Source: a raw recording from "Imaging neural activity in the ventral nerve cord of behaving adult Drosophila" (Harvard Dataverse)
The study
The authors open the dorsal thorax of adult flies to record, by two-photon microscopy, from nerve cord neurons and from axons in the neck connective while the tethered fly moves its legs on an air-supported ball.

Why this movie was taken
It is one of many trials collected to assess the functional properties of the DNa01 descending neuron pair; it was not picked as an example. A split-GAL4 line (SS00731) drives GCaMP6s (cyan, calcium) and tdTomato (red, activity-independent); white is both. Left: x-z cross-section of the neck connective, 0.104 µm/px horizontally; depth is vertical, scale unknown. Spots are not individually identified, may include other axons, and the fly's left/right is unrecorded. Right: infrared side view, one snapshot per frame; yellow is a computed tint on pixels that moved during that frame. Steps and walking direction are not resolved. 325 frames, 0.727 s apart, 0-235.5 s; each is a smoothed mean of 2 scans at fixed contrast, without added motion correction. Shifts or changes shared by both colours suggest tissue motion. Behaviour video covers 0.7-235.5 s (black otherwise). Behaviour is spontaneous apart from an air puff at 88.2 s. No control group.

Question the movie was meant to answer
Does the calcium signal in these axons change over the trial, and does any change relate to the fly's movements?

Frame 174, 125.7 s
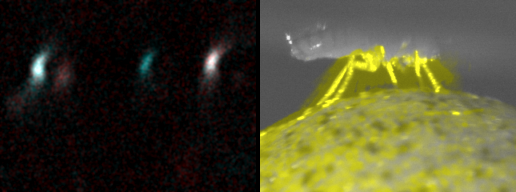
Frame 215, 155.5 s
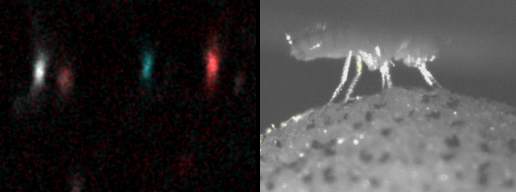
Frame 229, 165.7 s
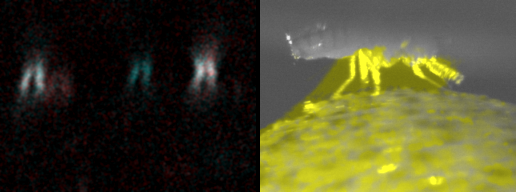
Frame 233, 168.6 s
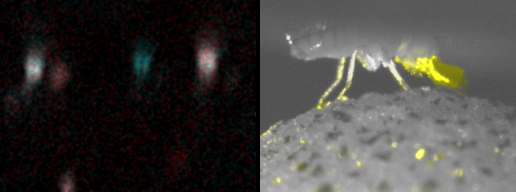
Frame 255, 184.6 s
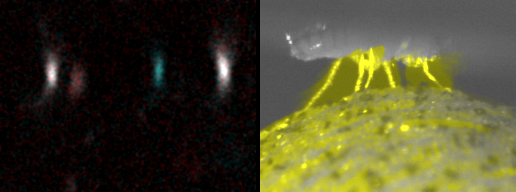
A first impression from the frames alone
One candidate axon stays calcium-high for about 5 s while the fly stands still, and the same side leads the next walk. Seen: at 154.1 and 155.5 s the fly is almost motionless. The axon beside the dim neighbour is GCaMP6s-rich or balanced, while the far axon is tdTomato-dominated. The notes put this one-sided decay at about 6 s, against 2-3 s after most halts, with a renewed rise around a brief movement at 152.7 s. The same axon is first to be GCaMP6s-rich at 160.6 s when walking resumes. At 188.3 and 197.7 s the side left higher in the pause again led the next bout. Inference: a lateralised descending drive may outlast movement and carry a side bias, such as an intended or interrupted turn, an asymmetric posture or a head movement, across a pause. Residual calcium giving that axon a higher starting point is the main alternative. The weak far-axon start at 218.1 s after a partner-biased pause is a partial counterexample.

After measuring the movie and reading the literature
One candidate steering axon fades slowly during one pause
In 1 of 19 testable pauses of one fly, calcium in one of two axons thought to form a left-right steering pair faded about three times more slowly than in its partner while the legs stood still, which may mean that one side was still being driven, although this is a single case picked because it looked slow and that side did not reliably lead the next walk.

First, what is missing: the central test, whether this axon was firing while the fly stood still, cannot be run on calcium movies without knowing each axon's indicator kinetics. The test of next-walk leadership was run and is not significant within this fly (p=0.19).

DNa01 is a left-right pair of descending neurons whose one-sided activity accompanies turning to that side. The spots here are only candidates.

Seen: the fly halts at about 152 s, makes one small step, then stands until about 159 s. During the step the axon beside the dim neighbour brightens again while its partner keeps fading. In the still period its half-time is 4.1 s, the partner's 1.3 s. At matched ratio it falls more slowly than in every other pause window of this fly, but those windows are few (3, 3 and 7) and overlap. It is 1 of 19 testable pauses, chosen because it looked slow. The fly's other trial has none in ten.

Against: with a zero floor or a Hill-type correction, the 78.5 s pause is as slow or slower, although it lies near floor for much of its length. In the partner axon a high start does go with slow decay (rho -0.69); in this axon it does not (rho -0.05). The preceding walk was unusually long, so calcium buffering remains possible. The estimated extra drive is 0.13-0.30 against 0.50 in walking, partly within the spread of other still frames.

Could processing have made it? Two-scan averaging and smoothing treat both axons alike and cannot slow one. Fixed display contrast and gamma could bend the ratio, but gamma from 1 to 2 leaves this pause slowest of those tested. Clipping is small, red and tissue position are steady, and five ROIs agree. The side view hides the far legs and head, and selecting this excerpt by eye is a real concern.

A second fly shows similar-looking holds in three pauses, but has almost no comparison pauses at those levels, so a slow axon is equally likely. Its link to the next walk is suggestive (p=0.019, seven pauses); pooled without the event it is p=0.11, and the cited 197 s example fails.

The nearest paper opened, PMC12279373, shows latent one-sided steering signals in DNa02 of immobile flies, and DNa01 hyperpolarising at a brief stop. What is left as new is one spontaneous, post-halt case in a DNa01 candidate. Persistent drive is an even bet; its cause and meaning are untested.

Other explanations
1. Passive decay plus ordinary pause-to-pause variation, picked by eye (about 25%). For: 1 of 19, post hoc; near is re-boosted by the step; the 197 s pause, also with a high start, is fairly slow (k 0.29); Hill and zero-floor fits do not isolate the event; in the FAR axon a higher start does go with slower decay (rho -0.69, p=0.002, n=17). Against: level-matched near slopes; in near, start level and prior 15 s level do not predict k (rho -0.05, -0.08, n=18); other2 at 53.8 s starts at 1.11 and decays at k 0.39.
2. Calcium or indicator buffering after a long walk (about 15%). For: about 35 s of walking preceded the event, the longest among the slow pauses listed. Against: no bout-length correlation (rho 0.05); near fell steeply in the short halts at 144.7 and 151.9 s (1.48 to 1.14, 1.35 to 1.11), though each is one frame. History-dependent kinetics are not excluded.
3. Unseen movement or posture (head, hidden legs, load): compatible with real activity and not excluded. Snapshot differences of the visible legs are as low as in quiet pauses.
4. Imaging or processing artefact (about 5%): see full report.
5. Slow kinetics or higher indicator level in the near axon of fly1 explain that fly's holds (about 50% for those holds).

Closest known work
PMC12279373 (opened), eLife 2025, nearest: Fig. 6 'Latent steering drives during immobility'. DNa02 hyperpolarises when the fly stops but still responds to lateralised odour while immobile; tiny postural changes are not excluded. Fig. 1D caption: both DNa01 and DNa02 hyperpolarise in a brief stop, which speaks against DNa01 activity in pauses as a rule. Same: one-sided descending activity without walking. Left as new: a spontaneous, post-halt, one-sided case in a DNa01 candidate, by calcium, in one pause.
PMC12778575 (opened): DNa01 right-left calcium difference follows rotation; walking versus non-walking means; no left-right analysis of pauses in the passages read.
PMC6197219 (opened): the source; DNa01 turn asymmetry.
PMC9605690 (opened): few DNs encode resting; turn-encoding clusters; no pause carry-over in the passages read.
PMC3094176 (cricket neurons during standing and walking, cited in the eLife paper): not in the open collection.

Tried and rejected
Leader prediction, within-movie permutation: 28 strict pauses, end asymmetry versus next-bout asymmetry r=0.53, p=0.005; after subtracting residual decay r=0.41, p=0.02; without the event r=0.31, p=0.11; fly3 r=0.20, p=0.19; main movie r=0.44, p=0.10; fly1 r=0.75, p=0.019 (7 pauses). Looser definition (37 pauses): r=0.43, p=0.011; without the event r=0.38, p=0.029; fly3 r=0.19, p=0.20; fly1 r=0.59, p=0.016 (14). Asymmetry versus left-right difference in rise: strict r=0.13, p=0.26; loose r=0.14, p=0.22. Many variants, uncorrected; not established.
Left-right log rate difference: event 1.18, largest of 19 fly3 pauses that qualify; next is 0.81 (other2 153.4 s), where near k (0.35) is ordinary and far is fast; fly1 85.6 s gives 1.17.
Fly1 level-matched: near is nearly flat around 0.95 late in the 119.8 s pause but falls at levels above 1.4; no adequate comparison pauses.
ROI, neighbour bleed and gamma as causes: rejected. Turn direction could not be measured. Checks failed on an array error and were rerun.

